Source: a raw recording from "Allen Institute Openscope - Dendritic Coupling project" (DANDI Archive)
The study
Awake head-fixed mice, free to run on a wheel, watch Gabor-patch sequences and natural movies whose patterns are violated in later sessions. A dual-beam two-photon mesoscope images two depths of a visual cortical area at once, to ask whether coupling between apical dendrites and cell bodies depends on how well visual input matches predictions.

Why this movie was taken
It is one of many recordings in the collection, here with regular sequences and no violations; the excerpt was not chosen for its content and may be uneventful. Female mouse 698808 (Rbp4-Cre;Camk2a-tTA;Ai93), 92 days old, posteromedial visual area. Layer 5 pyramidal neurons express GCaMP6f (brighter when calcium rises with activity). Left: nominal depth 22 µm, aimed at apical dendrites. Right: 336 µm, aimed at cell bodies. Bright cells may ghost at the same spot in the other panel. Blank screen 0 to 9.8 s, then Gabor sequences to 50.1 s (four 0.3 s images plus 0.3 s blank, every 1.5 s). Wheel speed is near 0 except about 1 to 3 cm/s at 20 to 25 s. Recorded at 9.5 Hz, 3 raw frames averaged per movie frame (about 0.31 s); motion-corrected and denoised by the authors; fixed contrast set separately per panel. Scale not recorded.

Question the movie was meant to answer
Does fluorescence change in either plane, where and when, and is any change related to the visual sequences, to running or to the other plane?

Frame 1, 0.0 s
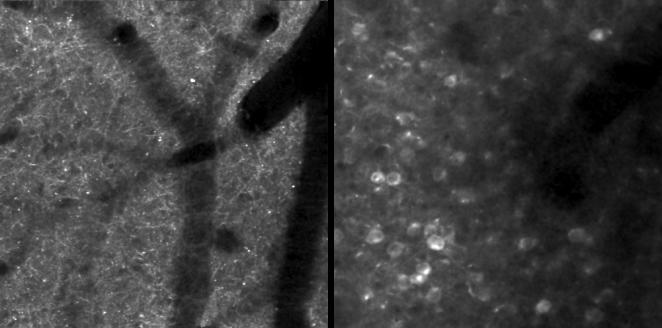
These are layer 5 pyramidal neurons, viewed at the two ends of their main axis. Their cell bodies lie deep and integrate basal input into spikes, while their apical dendrites climb to layer 1 and branch into tufts that, in general, receive much long-range feedback from other areas. Back-propagating spikes and local dendritic calcium spikes can link the two compartments, and the experiment asks whether that coupling changes when visual input violates a learned sequence. This recording supplies the regular case.

In the shallow plane, GCaMP6f fills a dense mesh of fine processes and bright puncta, probably tuft branches cut lengthwise or end-on. Blood vessels interrupt it because they carry no indicator and their blood absorbs light. The broad dim region in the deep plane resembles the large surface vessel's shadow, so silence there cannot be assumed. Deep somata appear as rings because GCaMP6f is largely kept out of the nucleus, as in the adjacent pair in the close-up.

The mouse is still and the screen blank, so this is a pre-stimulus state. Some somata outshine their neighbours, but one frame cannot separate high calcium from strong expression or better focus, and no dendrite can yet be matched to its soma.

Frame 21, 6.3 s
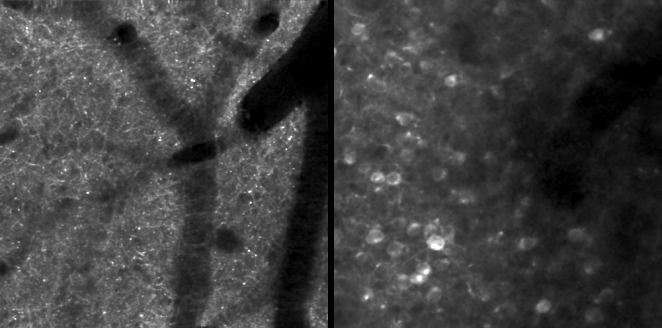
With the screen blank and the mouse still, individual layer 5 neurons are firing spontaneously and not as a group. The left soma of the adjacent pair begins to brighten at 1.6 s, is at its peak by 2.2 s, stays there until about 3.8 s, then fades to near its starting level by 5.4 s. Its touching neighbour does not brighten, which argues against a focus shift. GCaMP6f in general decays faster than this after a single spike, so the cell probably fired a burst, or kept firing, before its calcium was cleared.

A tuft process left of the vessel junction flashes at 1.3 s and is half gone at 1.6 s, before that soma has clearly risen, so it need not belong to it. A small deep spot below the pair lights in the same frame as the process, in a different position, and is the better-timed partner, although it flares again at 4.7 s without it.

A second soma, well up and to the right of the pair, flares at 5.0 to 5.4 s and has dimmed by 6.3 s, while one near the deep plane's edge brightens late and is still up. By 6.3 s many puncta beside the large vessel have brightened, possibly tuft branches sharing calcium entry, although a slight depth shift could contribute.

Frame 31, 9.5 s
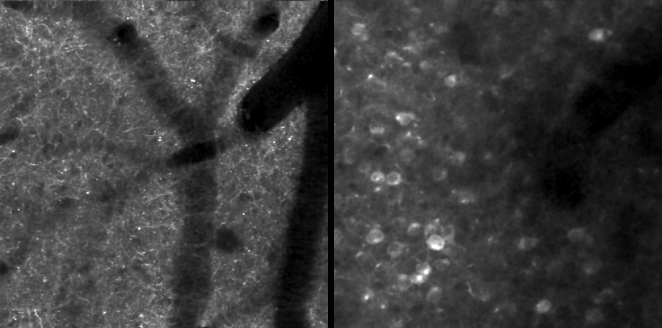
Layer 5 is still firing spontaneously and cell by cell, since every event here precedes the first Gabor. A large bright soma in the lower cluster flares at 6.6 s and fades over the next second. Then a soma up and to the right of the adjacent pair, lower than and distinct from the one that flared at 5.4 s, fires for the first time. It is dim at 7.9 s, the brightest in its neighbourhood at 8.5 s, and much faded by 9.5 s. The steep rise and roughly one-second fall suggest brief bursts, unlike the earlier prolonged event in the pair, whose cells stay steady now.

Just below and to the left of the second cell, a nearly invisible soma emerges by 8.8 s, peaks at 9.1 s and remains visible at 9.5 s. Two neighbours active within about half a second could share input, but one coincidence is weak evidence. The soma near the plane's edge has faded.

In the shallow plane, a short process near the lower left edge brightens only at 9.5 s, possibly local calcium entry in one tuft branch. No strong dendritic flash accompanies either somatic burst; the active cells' tufts may lie outside this plane or field, or their bursts may have weakened before reaching it.

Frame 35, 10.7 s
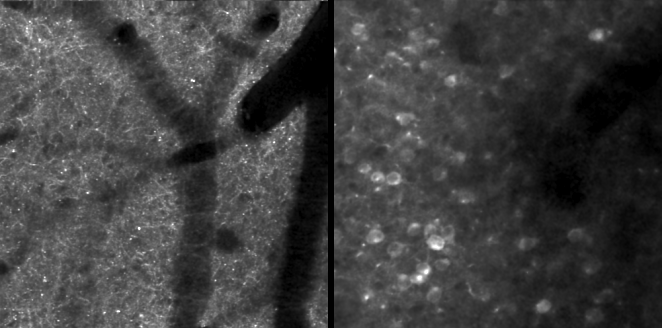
The first Gabor sequence starts at 9.8 s, and layer 5 responds, if at all, with a few cells rather than a population wave. The small soma just above and left of the adjacent pair stays dim through 10.1 s, then brightens abruptly at 10.4 s and holds at 10.7 s. That is about 0.6 s after onset, so if it is visually driven, a later Gabor in the sequence is a likelier trigger than the first. The pair's left soma brightens modestly at 9.8 to 10.1 s and then eases back. Farther up, a fine punctum appears at 10.4 s, and a faint soma to the right has emerged by 10.7 s.

These staggered onsets could reflect different stimulus preferences, but spontaneous firing looked similar, so repeats are needed. The soma active at 8.8 s has decayed, as expected once its firing stopped.

In the shallow plane, the process at the lower left edge has faded, and no widespread tuft signal marks stimulus onset.

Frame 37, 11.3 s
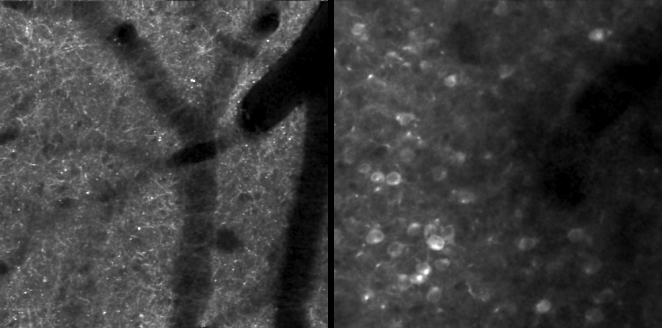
Layer 5 activity turns over cell by cell as the first sequence ends, with no population response to its last Gabor (10.7 to 11.0 s) or to the blank that follows. The small soma above and left of the adjacent pair, which brightened at 10.4 s, has lost most of its signal by 11.0 s, and the punctum farther up that lit with it fades just as fast. Those declines of under a second fit brief bursts followed by calcium clearance. The neuron that fired before the stimulus, above and right of the pair, only continues its slow decay, and no soma clearly rises in its place apart from a slight increase in the lower cluster. The adjacent pair stays nearly steady.

In the tufts, changes are confined to single puncta. One near the left edge holds through 11.0 s and is much dimmer at 11.3 s, while another, nearer the branching vessel, brightens at 11.3 s. These could be local calcium signals in separate branches, or fine processes shifting slightly in depth. Neither can be tied to a particular soma, and the second sequence is only just starting, so its effect cannot yet be judged.

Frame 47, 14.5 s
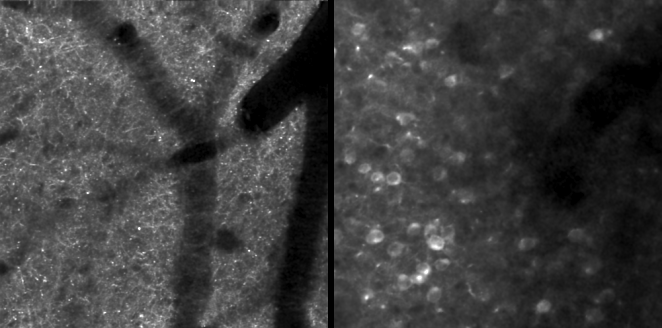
Individual layer 5 neurons keep firing on their own schedules through the second and third sequences, then several become active together at 14.5 s, early in the fourth. The small soma above and left of the adjacent pair brightens again by 12.6 s, fades by 13.6 s and is up again at 14.5 s, but its three bursts so far fall at different points of the sequence, so visual locking is unproven. The large soma below the pair climbs from 12.3 s, during the second sequence's fourth Gabor, peaks at 12.6 s and subsides, with no comparable rise in the third.

In the tufts, a small group of neighbouring puncta beside the central vessel flashes at 12.0 s and is largely gone by 12.3 s, suggesting calcium entry across branches, perhaps of one neuron. No soma clearly flashes with them.

At 14.5 s thin branches near the shallow plane's upper left edge begin to light just as a small deep spot near the upper left, the one seen at 10.4 s, brightens. The spot does not copy the branches' shape, so it could be a trunk or small soma of the same neuron. It also flared at 12.6 s with no such branches, so any coupling is partial.

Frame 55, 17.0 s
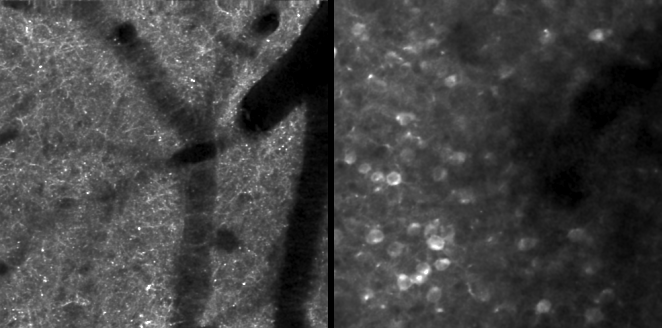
One branched tuft and one small deep structure now fire together repeatedly, the most consistent link between the planes so far. The thin branches near the shallow plane's upper left edge are brightest at 14.8 s, fade, and light again at 16.1 to 16.4 s; the deep spot near the upper left peaks in the same frames. Their shapes and positions differ, so ghosting is unlikely, and one neuron's back-propagating bursts or dendritic spikes could explain both.

A previously faint soma at the upper border of the vessel's shadow flares between 16.1 and 16.7 s, and a thin process near the shallow plane's upper edge rises weakly with it. Late in the fifth sequence (from 15.8 s) a lower-cluster soma climbs stepwise to its highest level at 17.0 s, together with a short process and puncta near the shallow plane's lower edge, another plausible but single match. The pair's right soma is flat until 16.4 s, then rises abruptly to 17.0 s, suggesting a burst; its left partner changes little.

The small soma above and left of the pair stays elevated from 14.5 to 16.7 s across a sequence boundary, which weakens any case for onset locking. With the mouse still, running cannot explain these events.

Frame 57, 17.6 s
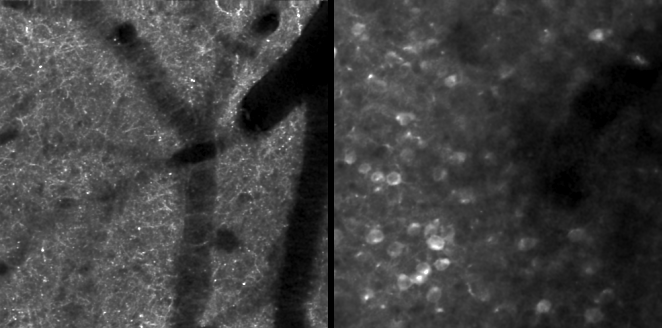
A layer 5 neuron probably drives calcium through much of its visible tuft at once. At 17.3 s a looping branch near the upper edge, a process along the large vessel's border and a short segment between them flare together, then dim but persist at 17.6 s. Such separated branches lighting together suggest one cell's dendritic calcium spike or back-propagating burst, and the still mesh argues against a focus shift.

In the deep plane, a small elongated structure at the border of the vessel shadow also brightens at 17.3 s and remains up. It does not mirror the branches' position or shape, so simple ghosting is unlikely. It is a plausible deep partner, but could be a dendrite rather than a soma.

The loop is faintly visible at 17.0 s, possibly before the sixth sequence (from 17.3 s), so visual drive is uncertain. Meanwhile the lower-edge tuft signals have faded and the pair's right soma is declining.

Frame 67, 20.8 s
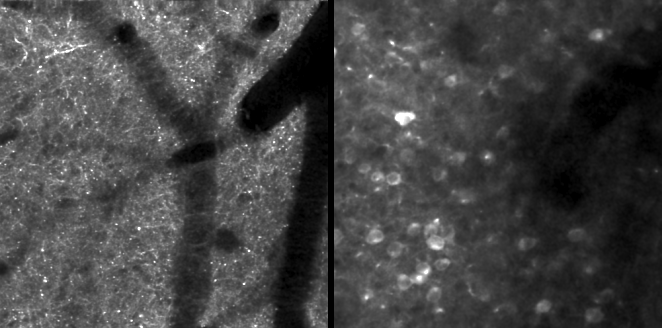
The mouse starts to run near 20 s, and a layer 5 neuron above and to the right of the adjacent pair undergoes a strong calcium rise by 20.8 s, after staying near baseline through 20.2 s, which suggests a high-frequency burst. In the shallow plane, branched processes near the upper left edge, different from those of 14.8 s, light at the same time. They match neither the soma's shape nor its position, so ghosting is unlikely. One cell's burst and dendritic spike could explain both, though a soma well to the pair's right also flares then.

Many scattered puncta brighten abruptly as running begins. Far more puncta gain signal than lose it while the vessels stay dark, so a calcium rise with locomotor arousal is likelier than a pure depth shift, which should dim about as many. The eighth sequence (from 20.3 s) is another candidate, although earlier sequences evoked nothing similar.

Earlier, at 18.0 s, a larger branch-wide event occurs: processes along the central vessel and several segments on both sides of it flare with a soma in the deep plane's lower right, and both decay over the next half second, another possible pair. The branches near the upper left edge and their deep spot also light together then, for the third time. The 17.3 s loop has faded.

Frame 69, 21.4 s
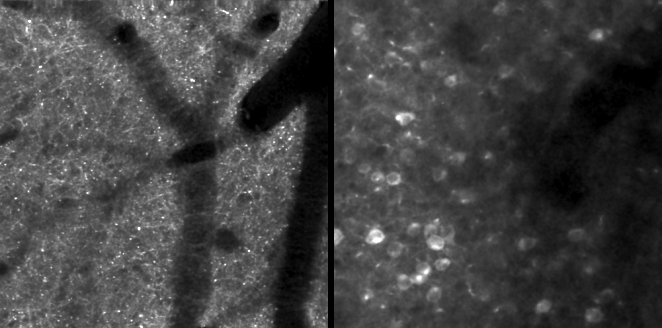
Activity passes to other layer 5 neurons while the tuft event collapses faster than its candidate soma. The branches near the shallow plane's upper left edge have largely lost their signal by 21.1 s, whereas the soma above and right of the adjacent pair is still very bright then and only partly faded at 21.4 s. This mismatch does not rule out a single neuron: thin dendrites, with more membrane per volume, generally clear calcium faster, and the soma may have kept firing. It does show that the branches are not a ghost of the soma.

Below the pair, a large soma and another at the plane's left edge brighten together at 21.4 s, during the eighth sequence's fourth Gabor. The pair is steady, which argues against a focus shift. Shared visual or running-related input is possible, but neither is established by one coincidence. No equally strong tuft flash accompanies them, and continued running has not recruited the visible somata as a group.

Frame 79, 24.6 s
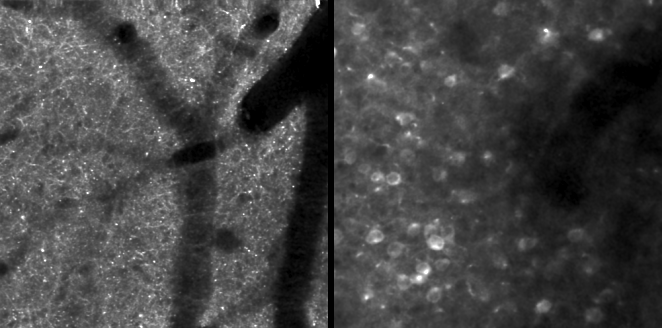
Layer 5 activity keeps passing between individual neurons while the mouse runs. The earlier active cells recover first: the large soma below the adjacent pair and the left-edge soma dim markedly by 22.1 s, and the soma above and right of the pair is near its resting level by 23.0 s, consistent with calcium clearance after firing stopped.

At 23.3 s several short tuft segments scattered across the upper part of the shallow plane flash together, and a small elongated structure in the deep plane, probably a dendrite rather than a soma, lights in the same frame. Both hold at 23.6 s and are much weaker by 24.0 s. Their positions differ, so ghosting is unlikely; one neuron's trunk and tuft could share a spike, but this is a single coincidence.

Near the upper border, the soma that fired at 16.1 s builds in steps from 23.3 to 24.6 s, and a thin process near the shallow plane's upper edge rises with it, as it did more weakly then. It had no such companion when it fired at 19.2 s, so only some of its bursts may invade the tuft. A neighbour below and left climbs late, to a peak at 24.6 s. Scattered puncta stay elevated throughout the run, while most somata are steady.

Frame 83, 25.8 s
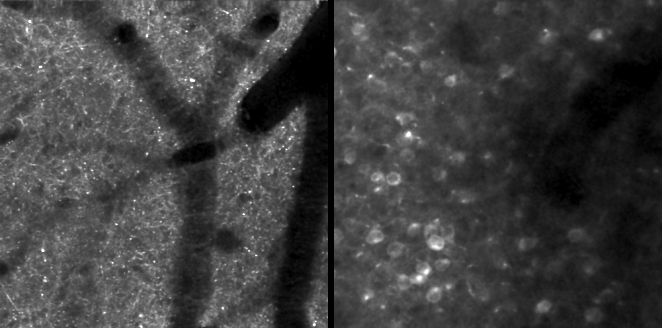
Several tuft branches and a layer 5 neuron above and right of the adjacent pair show calcium rises together at 25.5 s, another plausible but unproven soma-tuft pairing. A forked process by the left edge, thin segments near the lower edge and one nearer the upper left flare in the shallow plane. By 25.8 s the fork and the lower-left segment are weaker and the others nearly gone, while the deep signal has only partly faded. Their spread suggests dendritic spikes or back-propagating bursts in one or more neurons.

The deep flare is a compact spot at the rim of a faint round body, perhaps the base of a dendrite or a process crossing a soma. It lies near the neuron that fired at 20.8 s and may belong to it.

The flare falls within the eleventh sequence's third Gabor, near the end of running. Earlier sequences gave no consistent match, so neither cause is established. The two late-active neurons near the upper border have recovered substantially, consistent with calcium clearance.

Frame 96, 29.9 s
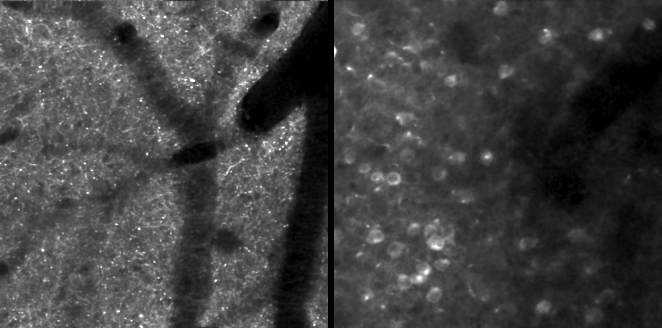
Running has ended, yet layer 5 somatic firing stays as sparse and asynchronous as before, so locomotion is not needed for it. The left-edge soma above the adjacent pair flares at 27.1 s and is largely back down by 27.7 s, fitting a brief burst. The small soma above and left of the pair emerges by 28.4 s and remains visible through 29.9 s, suggesting repeated firing with no clear tie to a sequence boundary.

Thin processes beside the large vessel flash for about half a second at 27.4 s, with no clear somatic partner. At 29.0 s a soma at the upper border brightens, and by 29.6 s the one by the shadow's upper edge flares again, this time without its earlier tuft process. At 29.9 s a soma well to the pair's right is rising, and a short branched tuft process right of the central vessel lights with it, in a different position, so they could be one neuron. That soma fired at 20.8 and 24.9 s without the process.

The scattered tuft puncta that rose as running began have not returned to rest. They dip near 26 to 27 s and climb again by 29.9 s, so whatever sustains them outlasts the movement; lingering arousal could do this, and a depth shift could contribute.

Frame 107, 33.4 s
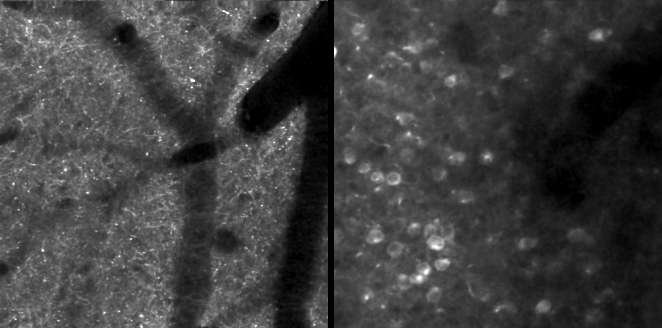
A layer 5 neuron near the upper left of the deep plane produces this interval's largest somatic calcium rise. It flares by 30.6 s, around the blank after the fourteenth sequence, and decays steadily to near baseline by 32.8 s, fitting one strong burst followed by clearance. Its wedge shape could be a soma with an overlapping dendrite. No comparable tuft flash appears, so its branches may lie outside the shallow field or its burst may have failed to invade them.

The compact spot that flared with several tuft branches at 25.5 s brightens again at 32.1 s, more weakly and without those branches. The soma well to the right of the pair, whose rise began before 29.9 s, is dim by 31.2 s and fires again by 33.4 s. It skips the fifteenth sequence, arguing against reliable visual locking, and the tuft process that lit with it at 29.9 s does not return. In other layer 5 neurons many somatic events weaken before reaching the tuft [PMC6974354], so such failures do not by themselves exclude a shared neuron.

A lower-cluster soma bursts at 31.8 to 32.1 s, drops within half a second, and rises again at 33.4 s. The scattered puncta dim by 33.4 s; falling tuft calcium or a depth change could explain that.

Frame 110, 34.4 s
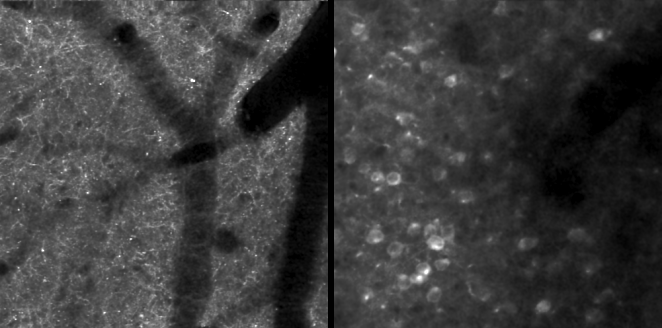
Both planes fall quiet together as the sixteenth sequence gives way to the seventeenth (from 33.8 s). The soma well to the pair's right loses most of its signal by 33.7 s and is faint by 34.0 s, and a lower-cluster soma, a left-edge neuron, the small soma above and left of the pair and a spot near the upper left fade with it. By 34.0 s none of the repeatedly active somata is clearly up. The adjacent pair and the largest lower-cluster soma stay steady, and the cells that fade return to their own resting levels, so a focus shift is unlikely to explain all of this.

The tufts lose signal over the same second. The scattered puncta that had been elevated since running began dim across the whole shallow plane and are back near their earlier resting level by 34.4 s. Such a shared ending, in somata and tufts alike, suggests withdrawal of a common drive such as arousal, although a depth change could add to the loss of puncta. It is a population-wide change and does not match any particular branch to a soma.

The new onset falls within this decline, and no visible soma clearly flares after it.

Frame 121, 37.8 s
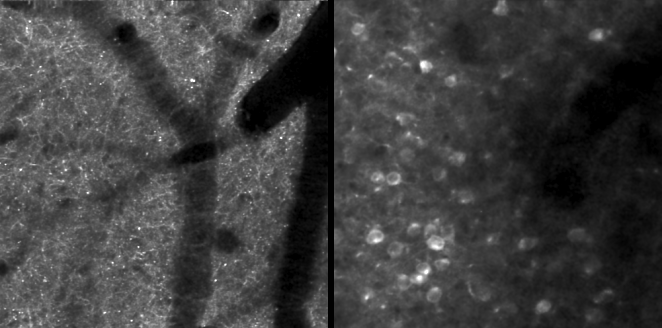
After about a second with no clear somatic activity, three layer 5 neurons fire early in sequences, though still not as a population. About 0.3 s into the eighteenth sequence (from 35.3 s), a soma to the right of the adjacent pair flares at 35.6 s and is largely recovered by 36.6 s, fitting a brief burst. It is not the neuron that fired at 20.8 s, which lies closer to and above the pair and stays quiet. A soma at the upper border brightens at the same time, dips at 36.2 s, and bursts again at 36.6 to 36.9 s, around the nineteenth onset. A third, near the upper left, rises weakly by 35.9 s, dims, then flares strongly by 37.2 s, early in the nineteenth sequence. Two of the three thus fire near both onsets, which hints at onset drive, but each had been silent at most earlier ones.

In the tufts, a row of puncta at lower left lights at 35.6 to 35.9 s, as it has done several times before, then fades. The steady pair favours dendritic calcium entry over a focus shift. Two somata flared then, so no pairing can be assigned, and the later, stronger burst near the upper left has no comparable tuft partner.

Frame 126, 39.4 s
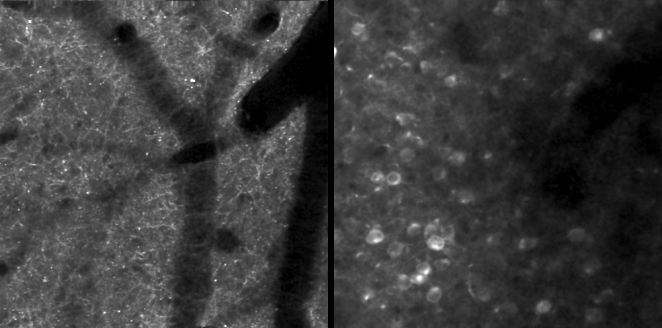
At least one layer 5 neuron's tuft undergoes the strongest dendritic event so far, most likely a dendritic calcium spike or back-propagating burst that floods many branches at once. By 38.1 s a process crossing the diagonal vessel, a fork left of the central vessel, a Y-shaped branch to its right and segments near the lower right light together. They hold at 38.4 s, fall sharply by 38.8 s and are near baseline by 39.4 s. Scattered puncta elsewhere also brighten, so more than one neuron may be involved.

The large soma below the adjacent pair starts to rise at 37.8 s, during the nineteenth sequence's fourth Gabor and one frame before any branch, and stays high through 38.8 s. Soma first and tuft second would suit a back-propagating burst, but its rises at 12.6 and 21.4 s were as large and had no such flash. A compact deep spot near the upper left edge jumps in the same frame as the branches and decays more nearly with them, so it is a rival partner. Faint deep streaks matching the branches' positions are probably ghosts.

The mouse is still, so running does not explain the event, and it precedes the twentieth sequence (from 38.3 s). Meanwhile the upper-left neuron fades by 38.4 s, and a left-edge soma fires by 39.1 s.

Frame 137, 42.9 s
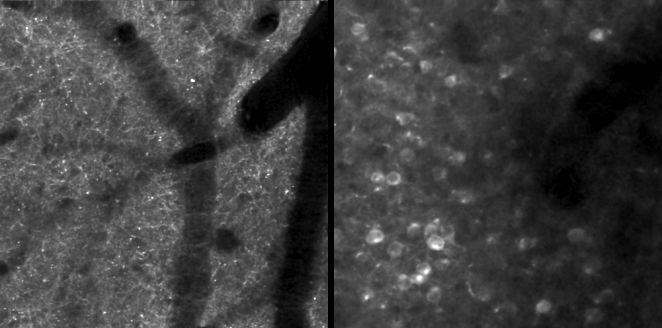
Layer 5 returns to sparse, local activity after the large tuft event, with no second branch-wide flash. The left-edge soma that fired around 39.1 s fades by 41.6 s. The large soma below the pair settles close to its resting level by 40.0 s, as expected once its firing stopped, then rises again modestly at 42.2 to 42.5 s, once more during a fourth Gabor.

In the tufts, two puncta left of the central vessel brighten one after the other. The one nearer the vessel junction rises at 41.0 s, peaks at 41.3 s and is gone by 41.9 s, while its neighbour below builds from 40.7 s and peaks at 42.2 s. Their different time courses in a steady mesh suggest separate, local calcium entry rather than one branch or a focus shift. No soma clearly flares with the first.

By 42.9 s a group of puncta right of that vessel brightens as two somata near the upper part of the deep plane become clearer. The twenty-third sequence started only at 42.8 s, too recently to credit the Gabor, and the mouse is still.

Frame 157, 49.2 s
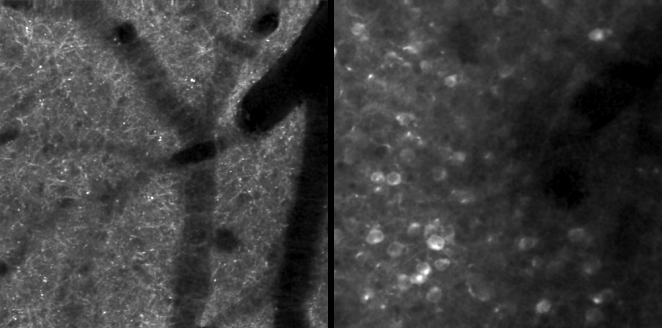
Layer 5 keeps cycling through single-neuron bursts that share no common phase of the sequence, and short tuft flashes accompany some of them. At 43.2 s a soma at the deep plane's upper border flares during a second Gabor, peaks at 43.5 s, and is much dimmer by 45.1 s; two separate tuft segments near the upper edge light in the same frame. They could be one neuron, but this soma's bursts near 35.6 and 36.9 s had no such companion. One of the two somata that became clearer at 42.9 s bursts twice, at 44.1 and 45.1 s. The large soma below the pair rises again at 45.4 s, in a fourth Gabor, peaks at 45.7 s and fades slowly.

The upper-left wedge, the neuron of 30.6 s, rises from 47.0 to 47.3 s around a blank, then decays over about two seconds. A process near the left edge and a nearby segment flash at 47.3 s, a possible partner absent at 30.6 s. A longer process along the large vessel's border lights at 46.3 to 46.6 s with no clear somatic match. A tight group at lower left lights at 48.2 s. At 48.5 s a structure in the lower right and a short tuft process brighten together, and both are fading by 49.2 s. The adjacent pair stays steady, which argues against a focus shift.

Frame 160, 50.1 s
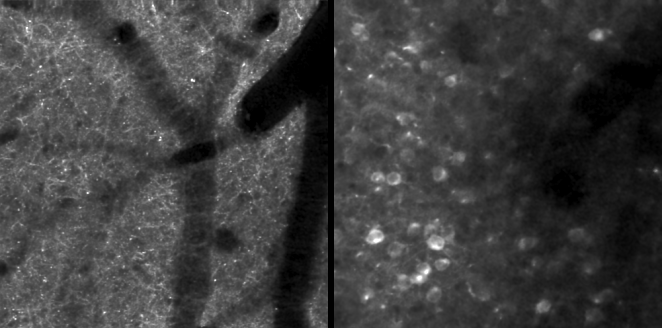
Three layer 5 neurons become active together late in the twenty-seventh sequence (from 48.8 s). By 49.8 s, during its fourth Gabor, the large soma below the adjacent pair brightens, a soma to the pair's right emerges, and a small lower-cluster soma flares. The small one is already much dimmer at 50.1 s, fitting a brief burst, while the other two are still climbing. The pair is steady, which argues against a focus shift.

The large soma's four earlier strong rises, at 12.3, 21.4, 37.8 and 45.4 s, also began during a fourth Gabor. Five starts falling within about 0.1 s of the same point in a 1.5 s cycle are unlikely to be chance, so this cell is probably driven late in the sequence. It skipped most sequences, so the drive is unreliable. With the mouse still, running is not required.

The tufts show no branch-wide flash like that at 38.1 s. Short processes near the upper edge begin to brighten at 49.8 s and are stronger at 50.1 s, rising alongside the soma to the pair's right, a possible match that the movie ends too soon to test. The large soma can be active without a branch-wide event, which leaves their earlier pairing plausible but unproven. The lower-right structure has faded.

